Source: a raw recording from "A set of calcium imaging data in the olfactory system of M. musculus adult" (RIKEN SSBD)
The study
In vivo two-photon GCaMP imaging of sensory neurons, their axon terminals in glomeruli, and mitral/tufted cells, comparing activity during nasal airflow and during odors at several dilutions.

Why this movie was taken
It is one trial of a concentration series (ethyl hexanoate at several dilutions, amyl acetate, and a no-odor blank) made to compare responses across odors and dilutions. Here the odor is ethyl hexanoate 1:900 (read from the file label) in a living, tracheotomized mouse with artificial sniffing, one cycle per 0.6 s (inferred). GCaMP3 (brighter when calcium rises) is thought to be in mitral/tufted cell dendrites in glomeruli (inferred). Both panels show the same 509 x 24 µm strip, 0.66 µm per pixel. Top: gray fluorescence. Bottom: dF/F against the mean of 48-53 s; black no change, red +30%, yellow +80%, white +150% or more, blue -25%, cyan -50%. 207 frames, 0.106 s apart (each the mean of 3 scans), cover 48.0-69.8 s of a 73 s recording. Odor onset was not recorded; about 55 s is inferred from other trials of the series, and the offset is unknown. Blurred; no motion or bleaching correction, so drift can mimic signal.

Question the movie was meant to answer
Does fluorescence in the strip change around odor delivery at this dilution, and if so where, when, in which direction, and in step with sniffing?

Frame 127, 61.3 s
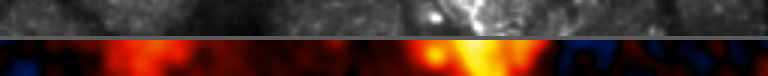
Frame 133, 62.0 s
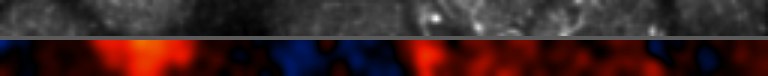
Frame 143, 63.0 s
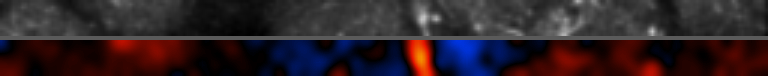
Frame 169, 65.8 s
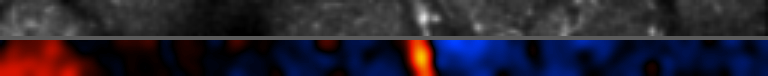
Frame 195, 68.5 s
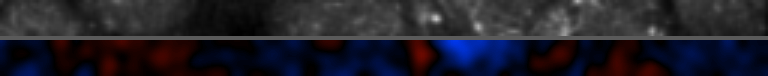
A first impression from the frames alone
One process or cell becomes strongly active as its neighbouring glomerulus empties, and stays active for seconds. Frames: at 61.3 s the signal centres on the compact body. By 62.0-62.3 s it has moved about 9 µm into the gap, onto an elongated process that then stands out in grayscale. This process keeps rising, to about +50% (locally about +75%) near 64.8-65.8 s, while the first and second glomeruli are below baseline. It then declines over about 3 s. In the sampled frames it shows no obvious sniff pulsing, unlike the tufts. During recovery (66.6-68.5 s) the signal shrinks from a full-height streak to a round central spot, as if thin neurites clear before a thicker core or soma. Established: GCaMP3 decays within a few tenths of a second after short trains, so calcium left over from the odor cannot explain this. Inference: persistent or rebound firing in one juxtaglomerular or tufted cell, released when odor input stops. The notes report the same structure at 1:100 and with amyl acetate but not at 1:8100 or in the blank. The main rival is a slow focus shift that brings another process into the plane.

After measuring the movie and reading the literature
A bulb cell lights up when its neighbour quiets
In one mouse smelling odors, a thin cell or branch between two odor-processing clusters brightened for seconds in three of three trials just as one strongly driven cluster fell silent, twice while the next cluster was still responding to the odor.

The tests that would settle the cause cannot be run: there is no z-stack, inert channel, cell tracing, stimulus record or second mouse. What follows is a timing link in three trials.

In the narrow gap between the first and second glomeruli lies a thin oblique process, about 8 um from a bright body. With ethyl hexanoate 1:900 it begins to brighten near 61 s, reaches about +160% at 64-65 s and is near baseline by 70 s, while both glomeruli are below baseline. Measured against its own flanks it is flat or slightly negative during odor, then rises above +1.2, so light from neighbours does not explain it. It shows almost no sniff rhythm. The body dims as the process brightens; nothing travels. The claim that it shrinks to a central spot is only half right: only the lower end clears early.

The same footprint lights up at 1:100 with ethyl hexanoate and amyl acetate (r 0.97, 0.92), not at 1:8100, and weakly in the blank. Three-scan averaging, blur and gamma could not create an event lasting seconds, and there are no repeated frames. Focus drift is unlikely: texture loss is similar at 1:8100, where nothing happens.

The replicates change the interpretation. In both 1:100 trials the process starts near 57.5 s, while the second glomerulus still pulses with each sniff, so odor offset does not explain it. The first glomerulus shuts off at 61.25, 57.0 and 56.8 s, within about a second of process onset in 3 of 3 trials. Of all strip columns, the 139 whose shut-off fits all three trials lie in that glomerulus. At 1:8100 it is hardly driven and the process stays silent.

Against this: there are only three events; in the main movie shut-off and odor end nearly coincide; other regions also rise near onset, though different ones each time; and the first glomerulus hardly changes as the process decays. A common cause or an unseen glomerulus remains possible. Rebound or disinhibition of a juxtaglomerular or tufted cell is inference, and glia are not excluded.

The nearest paper opened, PMC3578271, reports juxtaglomerular responses at odor offset (3%) and rebound firing. What would be new is timing by one glomerulus falling silent while its neighbour still responds. The probable source paper was not found, so whether it shows this is unknown. The next test is to vary odor duration and strength over many trials, with a z-stack and an identified cell.

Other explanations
1. Rebound at odor offset (first reader): about 10%. For: main-movie onset is near the general offset. Against: 2 of 3 events start near 57.5 s, during the response of glomerulus 2; none at 1:8100 after its offset. Stimulus times are not recorded.
2. Late drive from an unseen glomerulus or feedback, or a common cause that also silences glomerulus 1: about 20%. For: decay has no matching change in glomerulus 1; other regions also rise near onset. Against: those regions differ between trials, while only glomerulus 1 fits all three.
3. Focus or lateral drift: about 4%. For: slow texture drift in all movies, 0.5 px in Ehx 1:100. Against: footprint r 0.97 and 0.92, reversal within the trial in Ehx 1:900 and 1:100, similar texture loss at 1:8100 without the event. No z-stack or inert channel, so not directly testable.
4. Astrocyte or other glial process: about 6%. For: slow, smooth, seconds long. Against: the indicator is thought to be in mitral/tufted cells (inferred). Not testable here.
5. Calcium left over from odor: under 1%; the signal newly rises as glomerulus 1 falls.

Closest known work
PMC3578271 (opened at passages), nearest: in vivo two-photon imaging of mouse juxtaglomerular neurons. Same: calcium rises at odor offset (3% of responses); rebound firing after odor in 4 of 7 odor-inhibited cells; responsive cells near the glomerular border. Differs: OFF responses are tied to odor offset by varying duration. Left as new: onset timed by one glomerulus falling silent while the neighbour still responds to odor.
PMC3610170 (opened at passages): M/T imaging; sniff bursts can mimic offset responses in awake mice. Here sniffing is artificial (inferred) and pulses stay regular.
PMC6397952 (abstract only): some M/T cells respond to drops in odor concentration; no glomerulus-silencing link in the abstract.
PMC6397951 (abstract only): glomerulus-specific onset latencies of juxtaglomerular cells.
PMC6597857 (abstract only): cell-type dynamics under artificial inhalation.

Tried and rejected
Odor-offset locking (1:100 trials). Fixed delay from odor onset (about 6 s against 2.2-2.95 s). Rebound from glomerulus 2 (no event at 1:8100). Another glomerulus in the strip setting the time (column scan, a check: 0 of 139 matching columns outside glomerulus 1). Spill from neighbours (explains the early step, not the late rise). Repeated frames or saturation. Drift and focus. A single moving signal. Not possible here: z-stack, inert channel, cell tracing, varied odor duration, repeats in other mice.

